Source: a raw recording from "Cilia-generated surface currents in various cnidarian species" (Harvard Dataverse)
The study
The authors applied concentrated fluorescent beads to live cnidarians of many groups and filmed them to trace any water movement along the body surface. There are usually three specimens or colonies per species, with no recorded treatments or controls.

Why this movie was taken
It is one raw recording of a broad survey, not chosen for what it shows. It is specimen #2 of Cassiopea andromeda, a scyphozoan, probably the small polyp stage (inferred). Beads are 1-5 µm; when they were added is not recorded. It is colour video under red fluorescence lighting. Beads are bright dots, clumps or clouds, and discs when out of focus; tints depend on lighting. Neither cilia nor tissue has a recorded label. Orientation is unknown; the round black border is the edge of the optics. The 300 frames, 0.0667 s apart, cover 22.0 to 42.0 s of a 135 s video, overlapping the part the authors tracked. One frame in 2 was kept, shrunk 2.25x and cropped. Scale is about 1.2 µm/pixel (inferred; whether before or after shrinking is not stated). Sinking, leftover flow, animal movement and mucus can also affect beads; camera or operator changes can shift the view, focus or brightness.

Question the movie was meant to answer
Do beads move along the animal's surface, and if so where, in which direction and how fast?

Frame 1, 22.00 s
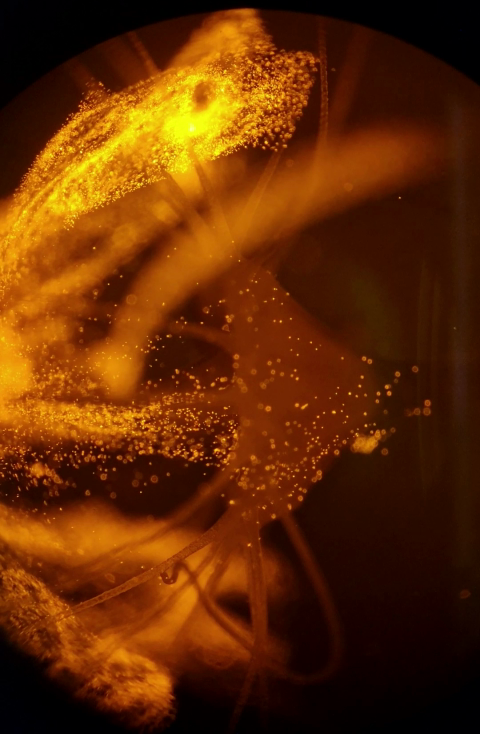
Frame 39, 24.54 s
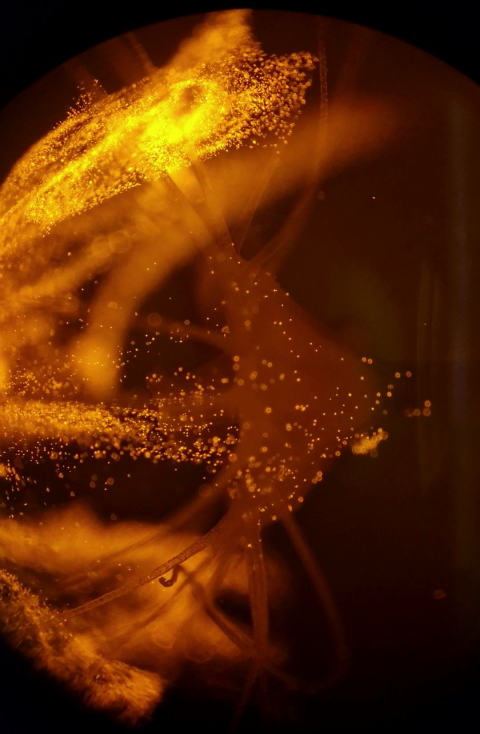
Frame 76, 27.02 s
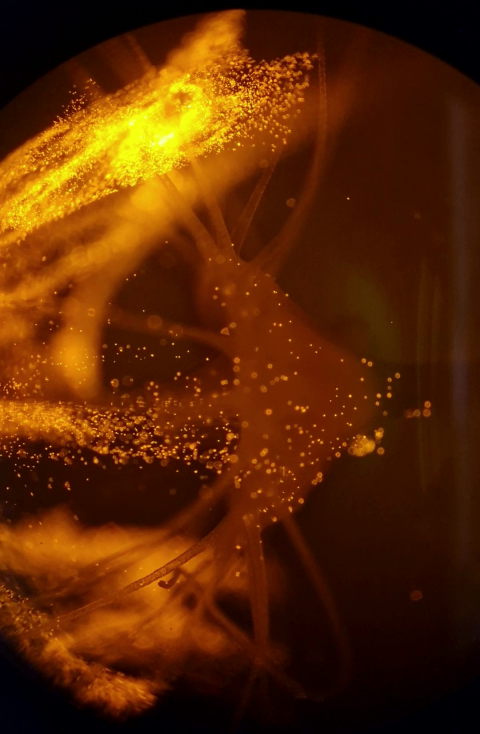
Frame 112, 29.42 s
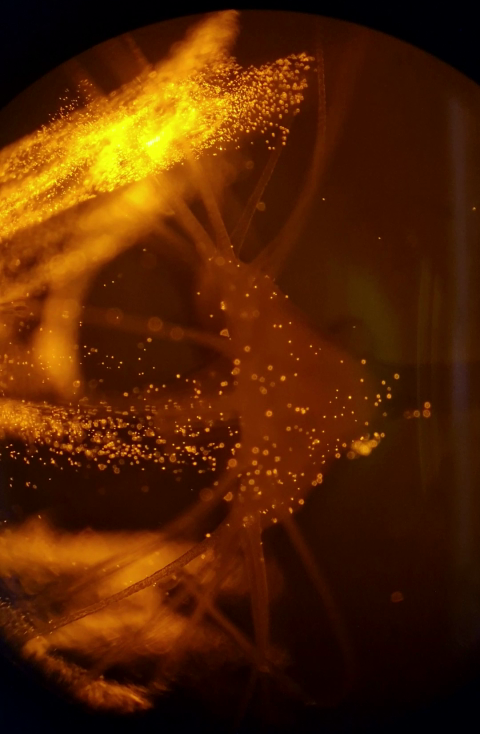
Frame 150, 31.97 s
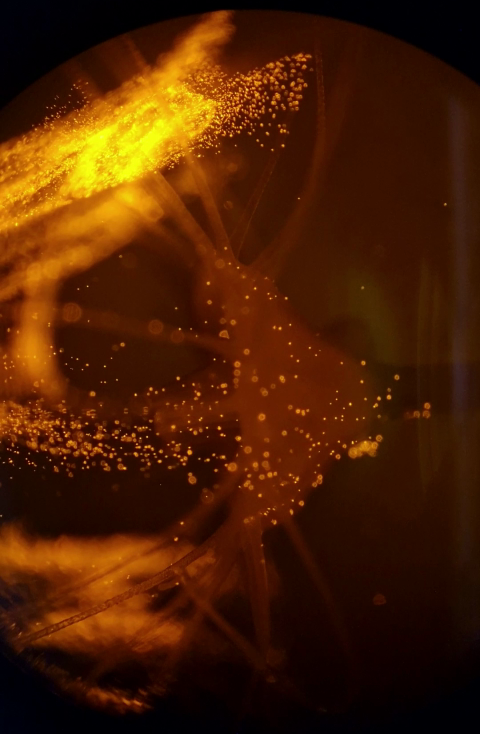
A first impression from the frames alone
Water is faster beside and behind the polyp than far away, forming a narrow axial stream with no sign of decay. Seen: flank-lane beads reach about 1.6–1.7 times, and the axial band about 1.4 times, the speed of isolated distant beads, while the band keeps its narrow shape for 20 s. Established: at this scale an inert body slows the water near it and would leave a slower wake. Inference: the polyp probably adds momentum through surface cilia, drawing water from the foot end and sending it off the mouth end. This would be a self-made through-flow in a polyp usually thought of as a tentacle-capturing sit-and-wait feeder. No cilia are resolved and bead depth is unknown.

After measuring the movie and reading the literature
Jellyfish polyp drives water along its body
Beads beside one flank of this small jellyfish polyp speed up from foot to tentacles, and water beyond its mouth runs faster than water farther away, probably because hair-like cilia on its skin push it; cilia were not tested here, and the study that made the movie already reports this foot-to-mouth current.

What cannot be tested comes first: no movie here has dead, model or cilia-arrested polyps, and bead depth is unknown. The cause is therefore inferred.

The polyp lies on its side, foot to the right and mouth to the left. Beads leave a clump near the foot, run along the lower flank, pass the tentacle ring and leave in a band beyond the mouth.

The first reader's numbers hold in this one animal. The flank lane moves at a median 1.19 px/frame, the axial band at 1.10 and four sharp distant beads at 0.75, giving 1.59 and 1.46. Without a speed cut the flank is 1.08. The band keeps its speed over about 240 px and loses about 5% in 20 s. It is less narrow than claimed, because the bead stream widens downstream.

Could this be a faster layer of moving dish water? Two measurements speak against it. Of 73 flank tracks heading for the mouth, 59 speed up. The 41 fast flank tracks are about as sharp as 37 beads stuck to the tissue, while known blurred beads are three to four times wider. An inert body would slow water at its surface and shelter the water behind it. So the polyp very probably pushes the water, with surface cilia the likely motor.

Several results count against a simple story. Blurred beads in open water are slower than sharp ones, and sharper axial beads are faster, so depth matters and the ratios are soft. The fast lane is on the lower flank; few upper-flank beads are fast. My earlier argument from stuck beads released at full speed failed: only 4 of 22 cases survived, the rest being mostly tracking swaps.

A wholly self-made through-flow is not shown. Distant beads hardly change speed on approach, and nearly all tracks in the two same-day movies go left. Ambient drift probably contributes.

Both other specimens show faster water near the polyp. In #3 this is clear per track, 1.10 against 0.44-0.71, though not when weighted by sample. In #1 it is weak, with inward flow near the centre. Neither shows the axial stream.

The source paper, PMC13111671, already reports foot-to-mouth currents and a ciliated surface in Cassiopea polyps, under 'longitudinal currents', with a high-speed surface layer. The off-body ratio and the stream beyond the mouth were not in the text read; its figures were unavailable. The finding is real, partly over-interpreted and largely known.

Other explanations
1. Faster layer of dish circulation seen in projection past an inert polyp (about 8%). For: twofold speed spread in open water, and sharper axial beads faster; shared leftward drift. Against: 59 of 73 flank tracks accelerate and the fast ones share the focal slab of the tissue. Sharpness cannot rule out a bead a small distance above the tissue.
2. Purely self-made flow without ambient part (about 35%). For: a fixed pushing body drags distant water the same way; filming began once water had settled. Against: near-constant distant speeds and common direction.
3. Leftover pipetting flow (about 3% as sole cause). Against: only about 5% slowing in 20 s.
4. Sinking (<2%). The paper's bound, below 1 cm/min, is too loose to exclude it by itself; it does not predict acceleration along tissue.
5. Camera or animal motion: excluded, about 0.03 px/frame.
6. Contraction jets (<1%): steady flow and a still calyx.

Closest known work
PMC13111671 (opened; source paper and nearest): same movies and species, same foot-to-mouth direction, ciliated surface and high-speed surface layer. Left as new: only the measured excess over distant water (1.59 and 1.46 in one animal), the stream past the mouth, and the caution about ambient drift.
PMC13319206 (opened, passages): black corals; cilia move water to the mouth and, on the polyp-free side, upward to the apical tips; cilia arrested with vanadate for oxygen profiles. Different animal, no wake comparison in those passages.
PMC7200650 (opened, passages): Porites lutea; ciliary vortices under ambient flow with cilia active and arrested. Has the control missing here, but vortices rather than an axial through-flow.
PMC12377810 (not opened, abstract only): pulsating corals move water by tentacle pulsing; muscular, not ciliary.

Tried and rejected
Camera drift, duplicate frames and animal motion: rejected as causes. Depth layering as sole cause: made unlikely, not excluded, by sharpness and acceleration. Stuck-then-released beads as proof of surface drive: tested and withdrawn, 4 of 22 clean. Purely self-made flow: disfavoured, not excluded. Fast open-water particle: set aside as a likely swimmer. Axial stream in the other movies: not seen. Projection could distort absolute speeds and ratios; selecting samples >0.3 raised the flank median from 1.08 to 1.19 but did not create the excess. Averaging and the 20 s excerpt: single tracks show the acceleration, but persistence beyond 20 s is unknown.

